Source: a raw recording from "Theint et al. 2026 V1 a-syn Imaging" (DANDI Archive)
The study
The authors inject primary visual cortex (V1) of Thy1-jRGECO1a mice with alpha-synuclein pre-formed fibrils, which seed aggregates, or a control solution, and image the awake animals through a cranial window over the following months, as a model of Lewy body dementia.

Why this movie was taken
It is one of many recordings of spontaneous or visually evoked activity collected to compare treatments over time. Here, 4 months after injection, a head-fixed mouse views drifting gratings; which injection it got is not stated. Upper-layer V1, two-photon. jRGECO1a brightens in neurons and their processes when they fire; it does not report aggregates. Left: fluorescence. Right: dF/F against each pixel's 30th percentile in this clip, 0% (black) to +61% (white), smoothed; faint flickering grain is photon noise. By protocol, gratings in one of 8 directions last 1 s, with 3 s of gray between; onsets and directions are not in the file. Excerpt of raw frames 325-924 of 1500 at 10 Hz, 4 averaged per frame (0.4 s), 0 to 59.6 s. Pixels 1.1 µm, each panel about 410 µm wide. Rigidly aligned; motion in depth and bleaching uncorrected.

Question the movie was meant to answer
Which neurons and processes change in brightness while gratings are shown, when, and how strongly?

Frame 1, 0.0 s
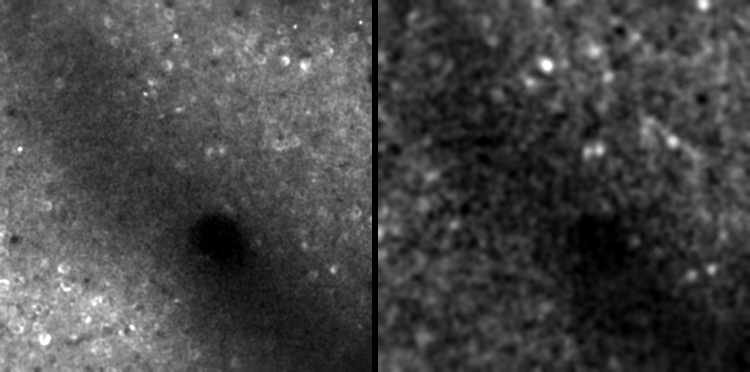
Excitatory pyramidal neurons dominate this upper-layer V1 field, since Thy1 typically drives expression in them [PMC6181368]. Many somata appear as rings because jRGECO1a largely stays out of the nucleus, and the haze between them is neuropil, the mesh of dendrites and axons. When a neuron spikes, voltage-gated channels admit calcium, which binds the sensor and brightens it; the signal then fades as calcium is cleared and the sensor unbinds. The dark round spot and diagonal band are probably a vessel in cross-section and the shadow of a larger one above, so activity there is under-sampled.

In mouse V1, cells preferring different grating directions lie intermixed, so each grating should recruit a scattered subset. The wider study asks whether seeded alpha-synuclein alters such activity.

At this moment shared activity is high while strong somatic firing is sparse. Neuropil stands about 17% above baseline across the shadow from the brightest cell cluster and about 14% around it. A few somata stand well above that: one strongly, an adjacent pair, and two near the vessel's far side. A thin process tens of micrometres long is also raised, probably a dendrite, with a bright spot that seems to match a soma lying on or beside it. The brightest cluster rises little more than its neuropil, so its brightness reflects expression or resting calcium rather than current firing. Whether a grating is on cannot be told.

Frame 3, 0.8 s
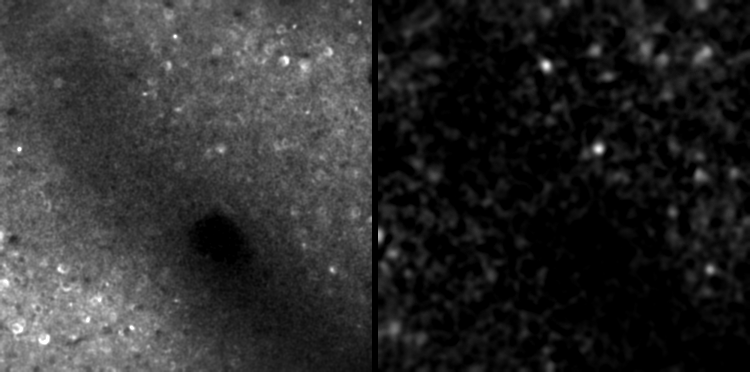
One soma in the upper-layer population, far across the shadow from the brightest cluster, flared beyond the top of the dF/F scale at 0.4 s and had lost about half of that by now. This fits a brief burst of spikes followed by clearance: in visual cortex of other Thy1-jRGECO1a mice the signal halves in roughly 0.11–0.18 s [PMC6181368], so even a steep fall within 0.4 s is expected. Of the adjacent pair, one cell rose and is still high while its neighbour faded, so the two are not firing in step. The process and the spot on it dimmed by 0.4 s and are now lost in the background, consistent with calcium clearing from a dendrite.

The neuropil was similar at 0 and 0.4 s, then fell together across nearly the whole field, from about 16% to 5% on the far side. A synchronized drop in local input, followed by clearance, would do this. Some cells also lost or gained clear outlines, but a resting cell's faint ring blends into the neuropil as its calcium falls, so movement in depth is possible without being needed. Whether the fall marks the end of a grating response cannot be judged from one event.

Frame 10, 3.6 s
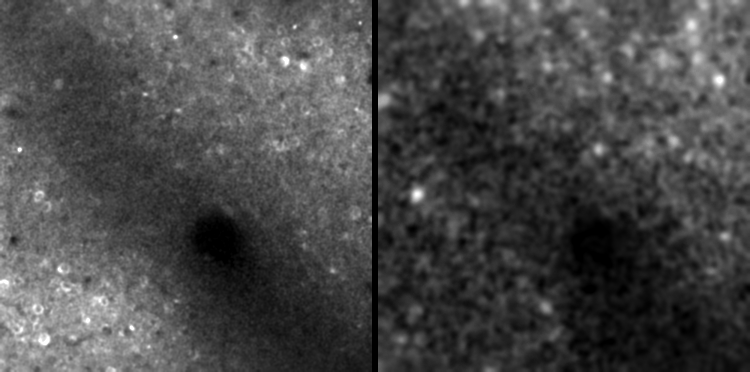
Neuropil activity probably fell to a local low and then rebounded. By 2.4 s nearly the whole field sat at or below baseline. The neuropil then climbed through 2.8 and 3.2 s, with the largest step in the last 0.4 s, strongest on the side of the shadow away from the brightest cluster. The vessel stays dark, so this is not a uniform brightness offset. Shared synaptic input to many dendrites and axons could produce such a rise, driven by a grating or by a change in arousal. Earlier, around 1.2–1.6 s, neuropil near the brightest cluster was briefly raised while the far side was quiet, so the two sides do not move as one.

Two widely separated somata rose together at 3.2 s and strengthened by 3.6 s, consistent with calcium building over successive spikes. One, beside the shadow, was not visible as a ring at 0.8 s, so a depth shift may contribute. The surviving cell of the pair faded by 1.2 s and is moderately raised again.

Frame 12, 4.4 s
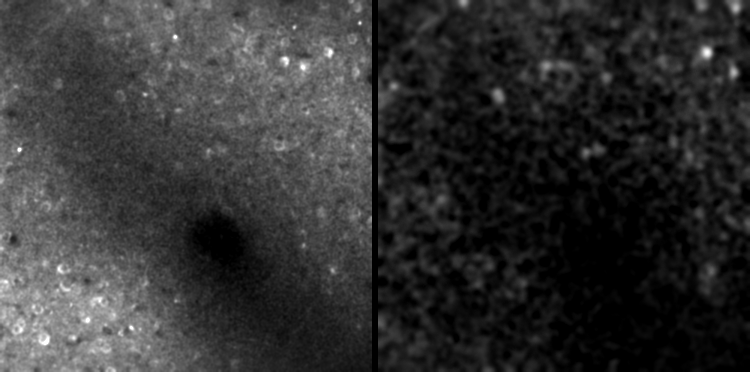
The neuropil rise was short-lived: on the far side of the shadow shared activity stepped down from about 22% to 16% by 4.0 s and to 7% by 4.4 s. Waning input followed by calcium clearance could do this within 0.8 s, and the roughly one-second rise and fall could fit a grating, but without onset times that is a guess.

As the neuropil fell, the far-side soma that flared at 0.4 s burst again. It went from little above its surroundings to off the dF/F scale at 4.0 s, then dimmed but stayed bright, consistent with another brief spike burst and then clearance. A soma nearer the field's edge rose with it, more weakly. The burst cell's two constantly bright neighbours changed far less, so the burst was not shared with them. The two bursts lie 3.6 s apart, near the 4 s grating cycle, though two events cannot establish a rhythm.

The two somata that peaked at 3.6 s faded. The one beside the shadow also lost its ring, as a resting cell does when it sinks back into the neuropil; movement in depth may contribute but is not required.

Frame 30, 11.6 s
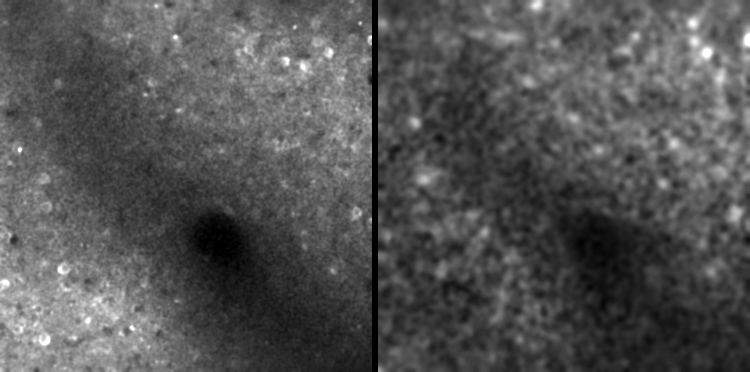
The local network swung through two field-wide rises, one at 7.6 s and its broadest activation so far at 11.6 s. Far-side neuropil climbed to about 17% at 7.6 s, when two somata on that side near the field's far edge flared, and settled near 10% by 8.0 s. Between rises, firing kept changing members: a soma at the shadow's edge was off the dF/F scale at 5.6 s, a different scattered set was bright at 8.0 s, and another soma flared at 9.2 s. Such turnover could reflect different preferred directions, but spontaneous firing would look similar.

By 10.4 s almost the whole field was at or below baseline; by 11.6 s neuropil had risen on both sides of the shadow, to about 26% on the side away from the brightest cluster. The soma that burst at 0.4 and 4.0 s fired again at 6.0–6.8 s, was moderately raised at 7.6 s, and is strongly active now, so it is recruited repeatedly.

The rises at 3.6, 7.6 and 11.6 s are spaced at 4 s, the period of the grating cycle, so visual drive is the leading explanation, with arousal at each stimulus an alternative. Neuropil in mouse V1 responds to gratings more reliably than nearby somata and coherently over at least 200 µm [PMC5519560], which fits this breadth.

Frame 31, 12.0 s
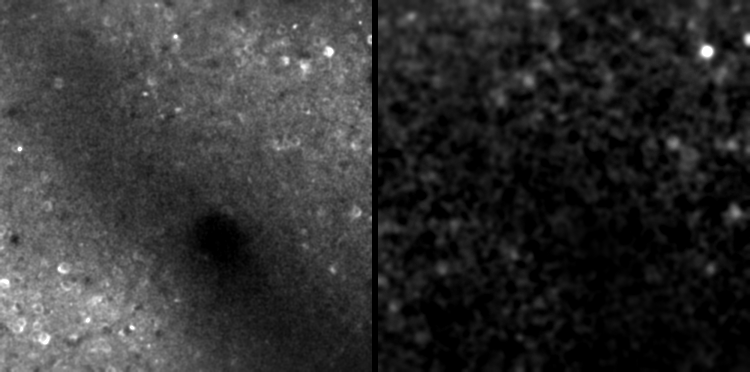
The field-wide rise has collapsed while a few neurons keep firing. Within 0.4 s far-side neuropil fell from about 26% to 6% and the cluster side to about 3%, whereas the repeatedly bursting soma, already high at 11.6 s, brightened further and is at the top of the dF/F scale. A neuron that gains calcium signal while everything around it dims cannot be following the neuropil, so it probably fired more spikes. Another soma at the field's edge also stays bright, and two or three fainter ones remain above baseline, while the bright spot beside the burst cell has vanished.

Withdrawal of shared input is enough to explain the fall. In Thy1-jRGECO1a mice the signal halves in roughly 0.11–0.18 s [PMC6181368], so most of it can clear between these two moments. Several rings in the brightest cluster stand out more clearly, partly because the neuropil around them has dimmed; a small depth shift remains possible. The surge peaked in a single 0.4 s sample, as a short volley of common input would, and the soma's firing outlasts it.

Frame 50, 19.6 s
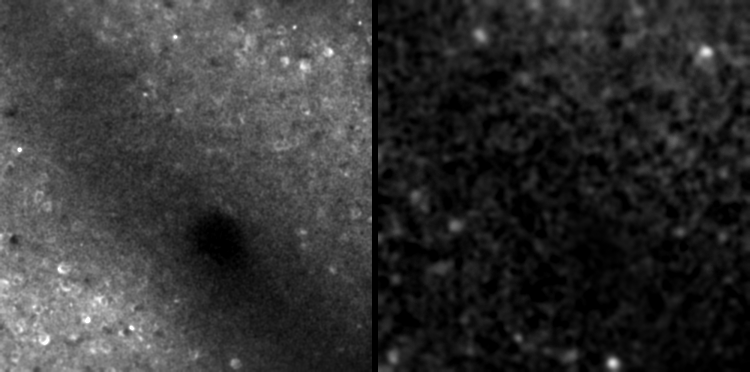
The repeatedly bursting neuron fell silent and fired again, twice, while its neighbours took turns. Its signal was still at the top of the dF/F scale at 12.8 s, partly gone by 13.2 s and at baseline by 14.4 s. At 15.6 s it was off the scale again as neuropil surged to about 15% on the far side and 10% around the cluster; a soma at the shadow's edge rose with it, and all had dropped steeply by 16.0 s. It fired once more at 18.4–18.8 s, when the surrounding neuropil was near silent, so this onset did not ride on shared input, and again now after a brief dip at 19.2 s.

Other cells fired between surges: one near the cluster-side field edge at 13.2 s and, more strongly, at 17.6–18.0 s; two in and near the brightest cluster at 16.8 s; another there at 18.0 s. Such recurrence could reflect direction tuning or responses after a grating ends, but onsets are unknown.

Neuropil was low at 17.2–19.2 s and is up again now to about 9%, mostly away from the cluster. Shared rises have now come at 3.6, 7.6, 11.6, 15.6 and 19.6 s, a regular 4 s rhythm that strongly suggests drive tied to the grating cycle.

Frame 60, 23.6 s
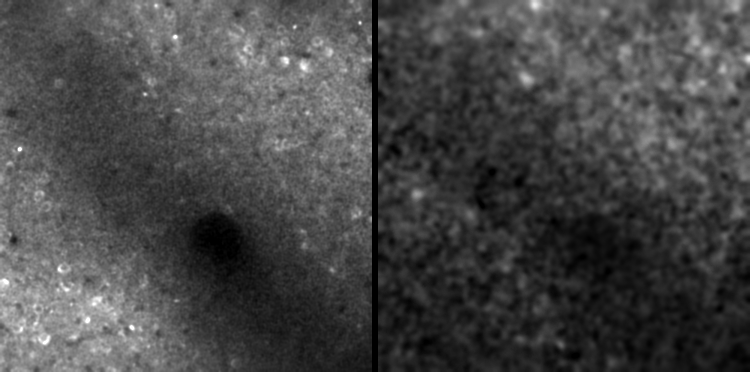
Shared activity on the far side of the shadow has surged, without a matching burst of strongly active somata. Neuropil fell to or below baseline across the field by 20.8 s, partly recovered at 21.2–22.4 s, was silent again at 22.8 s, then rose through 23.2 s to about 21% on the far side by 23.6 s, less around the brightest cluster. Many dendrites and axons receiving common input, often subthreshold for the cell bodies, could produce this. The surge comes 4 s after the rise at 19.6 s and so continues the series begun at 3.6 s, which favours drive locked to the grating cycle, although arousal or a movement at each grating could share that timing.

The repeatedly bursting neuron had nearly returned to baseline by 20.4 s and is now only moderately raised, at about 40%, so it is not simply following the size of the shared input. Two cells, one in the cluster and one beside it, flared at 22.4 s, between surges, and were almost gone 0.4 s later, as brief spike bursts would look with this fast sensor; the cluster cell was raised again at 23.2 s. A soma at the field's edge also lost its outline as it dimmed.

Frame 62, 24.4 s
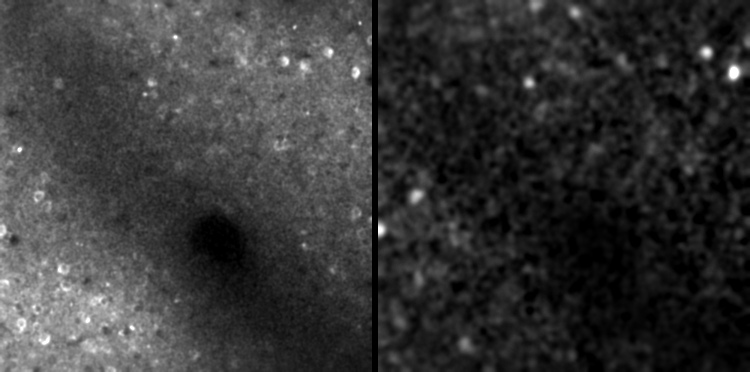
The repeatedly bursting neuron has fired again just as shared activity fell. By 24.0 s neuropil had dropped on the far side of the shadow from about 21% to 12%, while this cell, moderately raised at 23.6 s, jumped to the top of the dF/F scale; by 24.4 s it is dimming, as calcium clearance predicts. Its neighbour at the field's edge, which also rose with it at 4.0 s, is brighter still, so the two share recruitment times but not a time course. The two constantly bright cells beside them remain near the level of the neuropil. A soma at the shadow's edge, active with the surges at 11.6 and 15.6 s, is raised again too.

This repeats the sequence at 3.6–4.0 s and 11.6–12.0 s: a neuropil surge, then this neuron's strongest signal. The cell has now fired in or just after almost every surge, about once per 4 s cycle (0.4, 4.0, 11.6–12.8, 15.6, 19.6 and 24.0 s, weakly at 7.6 s). If gratings drive it, it must respond to most of the directions shown rather than to one or two; alternatively it follows arousal at each stimulus. Its delay of about 0.4 s could be slow integration or a response reaching past the stimulus.

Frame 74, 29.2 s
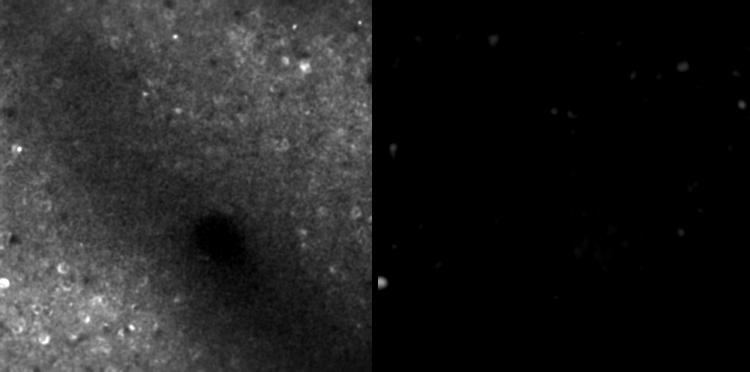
The network dipped, rose again on the 4 s rhythm, then fell to its lowest apparent activity so far, while a few neurons still fired. The repeatedly bursting neuron had faded by 25.2 s, its edge neighbour a little later than the neuropil. Neuropil rose slightly at 26.0 s, more around the cluster, was low at 26.8 s and rose to about 8% on the far side at 27.6–28.0 s, 4 s after the 23.6 s surge. Several far-side somata were active then, including one off the dF/F scale at the field's far margin and the one at the shadow's edge.

At 28.0–28.4 s the bursting neuron was raised again, more weakly than at 24.0 s, alongside one of its constantly bright neighbours. That neighbour, usually close to baseline, evidently can respond; it fades over the next 0.8 s, while the bursting neuron has vanished. Neuropil rise followed by this burst again suits the grating cycle; the small rise at 26.0 s, between surges, may be spontaneous.

By 29.2 s nearly the whole field is below baseline, while a soma beside the brightest cluster remains moderately bright after peaking at 28.8 s. The cluster rings keep their outlines, so reduced shared input is a better explanation of the silence than a depth shift.

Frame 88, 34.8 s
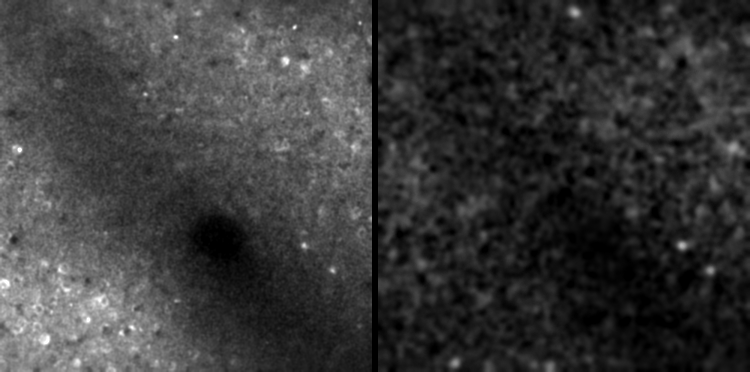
Shared activity recovered, different neurons fired strongly in turn, and the neuropil then dipped and rose again. Far-side neuropil climbed from its low at 29.2 s to about 8% at 31.6 s, 4 s after the 27.6 s rise. With it the soma at the shadow's edge reached the top of the dF/F scale and stayed there through 32.4 s, which implies sustained spiking rather than one brief burst; it had mostly faded by 32.8 s. By then another soma was off the scale. It lies beyond the two constantly bright cells, nearly 60 µm from the repeatedly bursting neuron, and was down to about 28% at 33.2 s, as brief firing and fast clearance predict. The repeatedly bursting neuron itself stayed at baseline throughout, the first shared rise to pass without it.

At 34.0 s neuropil was low again. By 34.8 s it is raised to about 11% on the far side, with two spots beside the vessel active, one already raised at 34.0 s. A ring on the far side is smeared and one constantly bright cell has dropped below baseline, so some tissue movement may contribute to this rise, which comes somewhat early for a strict 4 s cycle.

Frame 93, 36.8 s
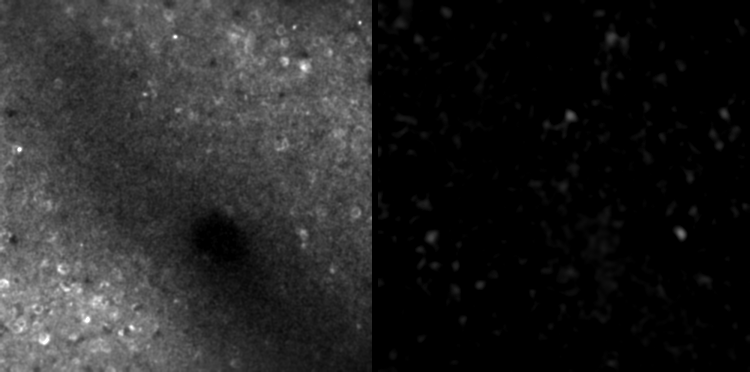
Shared activity stayed up for about a second, then collapsed, with the far side quieting first. Far-side neuropil dipped to about 7% at 35.2 s and was back near 11% at 35.6 s, the moment a 4 s cycle predicts, so the response fits grating drive although its onset was early.

At 35.6 s one soma on the far side went off the dF/F scale. It lies more than 50 µm from the repeatedly bursting neuron, which stayed silent through a second shared rise, so a different cell was recruited this time. It was mostly gone by 36.0 s, within what this sensor's fast decay allows. By 36.4 s far-side neuropil was at or below baseline, while the cluster side stayed modestly raised, with two neighbouring somata active there; by 36.8 s nearly the whole field was silent.

Withdrawal of shared input probably explains the collapse. The later fall on the cluster side could reflect input that differs between the two patches of cortex, or a slight tilt of the tissue. A cell beside the vessel brightens next to the spot active at 34.8 s, so individual firing continues in the silence.

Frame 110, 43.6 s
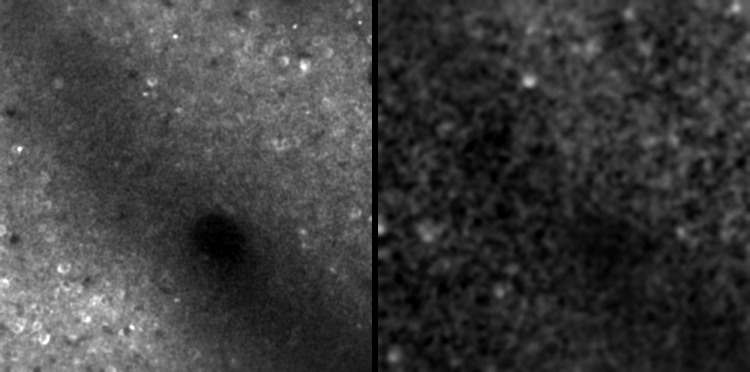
Shared activity has risen on both sides of the shadow after the quietest stretch of the recording so far. Neuropil rose slightly at 38.0 s, was silent at 38.8 s, and managed only about 4% at 39.2–39.6 s, where the 4 s rhythm would place a surge; it was near silent again from 40.8 to 42.8 s. By 43.6 s it is broadly raised, to about 12% on the far side, while the vessel brightens far less. This surge falls on the series running through 3.6, 11.6, 23.6 and 35.6 s, so the rhythm persisted while its strength varied. Weak responses to some grating directions, adaptation or lower arousal could each explain the nearly missed cycle.

Meanwhile, firing passed among scattered neurons: one in the brightest cluster flared at 39.2 s, one far-side soma at 40.0 s, and one beside the cluster at 41.2 s. That last cell was also raised at 36.0–36.4 s and is moderately raised now, so it is recruited repeatedly.

The soma at the shadow's edge is active again. It rose strongly with the surge at 31.6 s and weakly at 39.6 s, so it follows the shared rhythm closely. Its ring brightens with it, as expected when a dim resting cell gains calcium.

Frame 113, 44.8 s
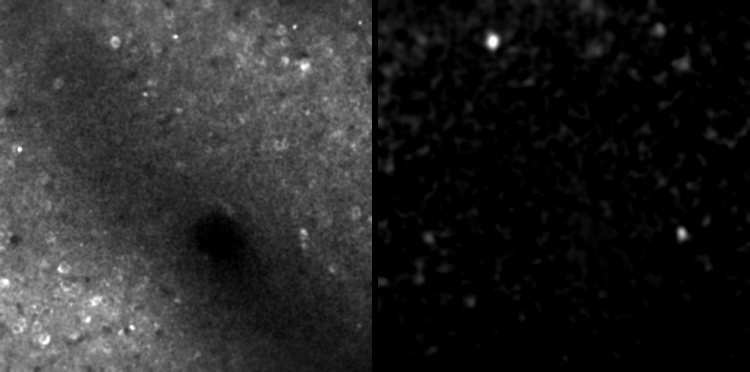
Shared activity collapsed in two steps while a few somata stayed bright or newly brightened. Neuropil fell sharply by 44.0 s, changed little by 44.4 s, then dropped to near or below baseline almost everywhere by 44.8 s. A rise and fall within about a second suits a response to a 1 s grating.

The shadow-edge soma stayed raised through 44.4 s, then faded together with its ring, so its firing outlasted the neuropil peak. At 44.8 s another soma, farther along the shadow and inconspicuous until then, appears as a sharp ring and is off the dF/F scale, and the pair beside the vessel has brightened, one of them clearly raised, as in the silence at 36.8 s. These cells fire in the trough rather than with the surge, so they may respond after a grating ends or fire spontaneously. A small depth shift could also exchange which cells are sharp and cannot be excluded.

The repeatedly bursting neuron rose only slightly above the neuropil at 44.0–44.4 s. Like the rises near 31.6, 35.6 and 39.6 s, this surge passed without its burst, unlike those before 29 s. Direction tuning, adaptation or a change in brain state could explain that.

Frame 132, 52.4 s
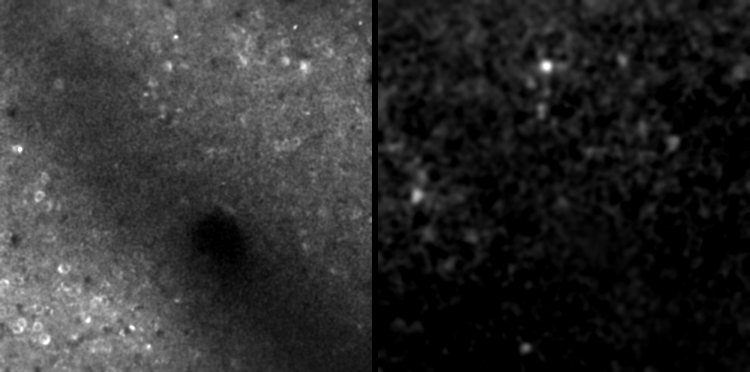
Shared activity stayed quiet, rose on the 4 s rhythm, fell nearly silent and rose again, while scattered cells fired in the gaps. At 45.6–46.0 s far-side neuropil was still nearly silent while one far-side soma and then a sharply ringed soma in the brightest cluster were strongly raised. Neuropil reached only about 5–6% at 47.2–48.0 s, around the expected time, with two somata strongly active at 48.0 s; a different cluster cell flared at 48.8 s. By 49.2 s the field was near silent. A brief rise at 50.0 s fell off the rhythm, and after another silence a wider one of about 9% came at 51.2 s without strongly active somata, consistent with common, largely subthreshold input. Discrete rises separated by silence suit grating responses, though these are weaker than most early ones and the rise at 50.0 s is unexplained.

By 52.4 s neuropil is low, most on the cluster side and near the vessel. A far-side soma near the shadow is off or near the top of the dF/F scale after brightening at 51.6 and 52.0 s, a stepwise build-up that fits calcium accumulating over successive spikes. Another soma on the shadow's opposite edge is moderately raised.

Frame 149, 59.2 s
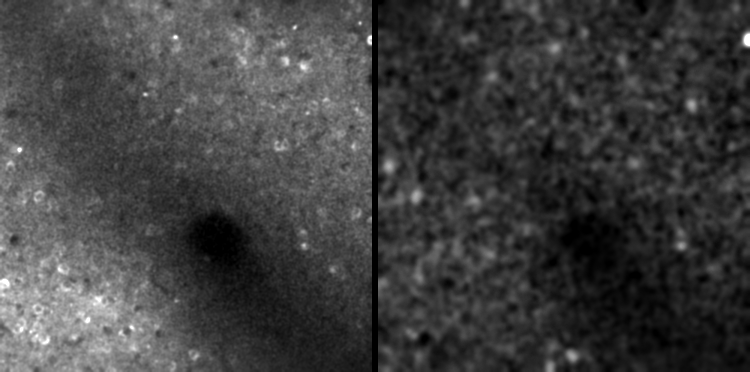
Shared activity rose three times, at 53.6, 55.6 and 59.2 s, with near silence between. At 53.6 s neuropil was modestly raised, more on the cluster side, and several scattered somata were active. The strongest rise since 43.6 s then came at 55.6 s, to about 13% on the far side and only 3% around the cluster, and was gone by 56.0 s. One far-side soma was strong at 53.2–54.0 s, nearly faded by 54.8 s, bright again at 55.2 s and dim by 56.0 s, so it fired at least twice.

At 54.8 s a neuron in the brightest cluster was off the dF/F scale while the neuropil was almost silent, so it probably fired without strong local input. Near the cluster-side edge, two neighbouring somata took turns: one was bright at 56.8 s, the other at 58.0 s, when a different soma across the shadow also flared.

By 59.2 s neuropil has risen on both sides, even around the brightest cluster. A soma cut by the far-side edge is off the scale; it is the one that flared at 11.6–12.0 s, not the bursting neuron's neighbour. The rises at 55.6 and 59.2 s continue the 4 s rhythm and favour drive tied to the grating cycle; the 53.6 s rise does not fit and may be spontaneous.

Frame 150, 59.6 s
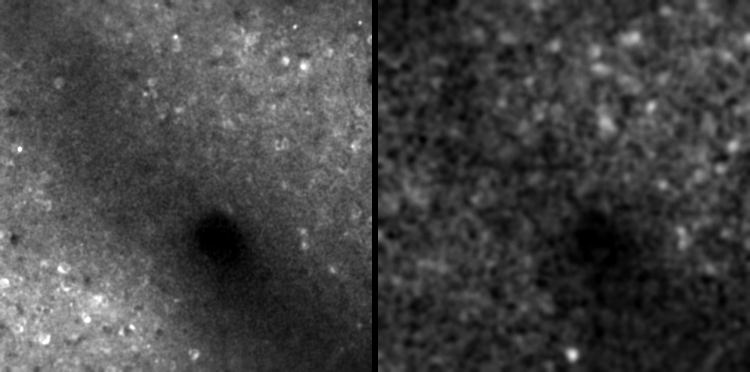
Shared activity is concentrating on the far side of the shadow rather than collapsing as the recording ends. There, several scattered soma-sized spots and the neuropil between them have brightened together, from about 11% to 17%, while the cluster side has eased slightly and the vessel stays dark. Common input continuing into that patch could recruit several cells weakly without strong bursts. The moment falls exactly on the 4 s series, so a grating response is the likeliest source, with arousal as an alternative. Some spots are diffuse, so out-of-focus cells or slight movement may add to the pattern.

The soma cut by the far-side edge fell from off the dF/F scale to about 40% in 0.4 s and lost its bright outline, a drop that fast clearance can produce. Of a neighbouring pair near the cluster-side edge, one cell strengthened as the other faded. The rising cell's body stays visible in both frames, so it is a good candidate for real firing. The repeatedly bursting neuron stands only slightly above the neuropil, and the clip ends before any later burst could be seen.

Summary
In this upper-layer V1 field, jRGECO1a reports two kinds of activity. Neuropil, the mesh of dendrites and axons, rises and falls over wide areas, probably with shared input, while scattered somata brighten as spikes admit calcium. Neuropil rises recurred every 4 s, near 3.6, 7.6, 11.6, 15.6, 19.6, 23.6 s and on to 59.6 s, usually strongest on the far side of the shadow. They reached about 26% there at 11.6 s but only about 4% at 39.6 s. Most fell within about a second, leaving near silence, as at 10.4, 29.2 and 36.8 s. One far-side neuron burst in or just after nearly every surge until 28.4 s, then stayed almost silent while other cells took over. Steep falls need no depth movement: in Thy1-jRGECO1a mice the signal halves in about 0.11–0.18 s [PMC6181368], and the fixed bright puncta did not dim or brighten with the surges.

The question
The movie answers much of this. It shows which structures changed and how much: far-side neuropil rose by roughly 4–26%, while single somata exceeded the +61% scale (4.0, 54.8 s). A 4.0 s period is the strongest rhythm in the field, about a third of the active cell-sized spots follow it, and it is absent from a recording of the same mouse facing a black screen. Activity is therefore very probably locked to the grating cycle. Many locked cells peak with the surge or within about a second, such as the soma at the shadow's edge; others fire 1–2.5 s after it, such as one near the cluster-side edge (9.2, 13.2, 17.6 s). Rises at 26.0, 50.0 and 53.6 s fall off the rhythm. Onsets and directions are unknown, so tuning, onset versus offset, and visual drive versus arousal at each grating cannot be separated. Alpha-synuclein's effect cannot be judged here.

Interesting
1. The repeatedly bursting neuron fired in almost every cycle for 28 s, often about 0.4 s after the surge (4.0, 12.0, 24.0 s), then missed the cycles that followed. Broad tuning followed by adaptation, a change in arousal, or slow drift out of focus could explain this. The change is clear, its cause is not; stimulus timing, pupil and running records with volumetric imaging would separate these.

2. Two far-side somata stay bright with usually little dF/F, though one reached about 40% at 3.6 s and the other about 25% at 28.4 s. High expression, raised resting calcium or poor cell health could explain this. The brightness is clear, its cause uncertain. Lifetime imaging with a calcium-sensitive probe, plus histology for cell stress and phosphorylated synuclein, could separate these.

3. Tiny bright puncta persist from 0.0 to 59.6 s with little dF/F. They may be sensor trapped in lysosomes, as reported for jRGECO1a [PMC4846379, PMC6181368], or autofluorescent lipofuscin. I am fairly sure they are not firing, but unsure what they are. Spectral imaging, LAMP1 staining and sensor-free littermates would help, as would comparing fibril with control mice.

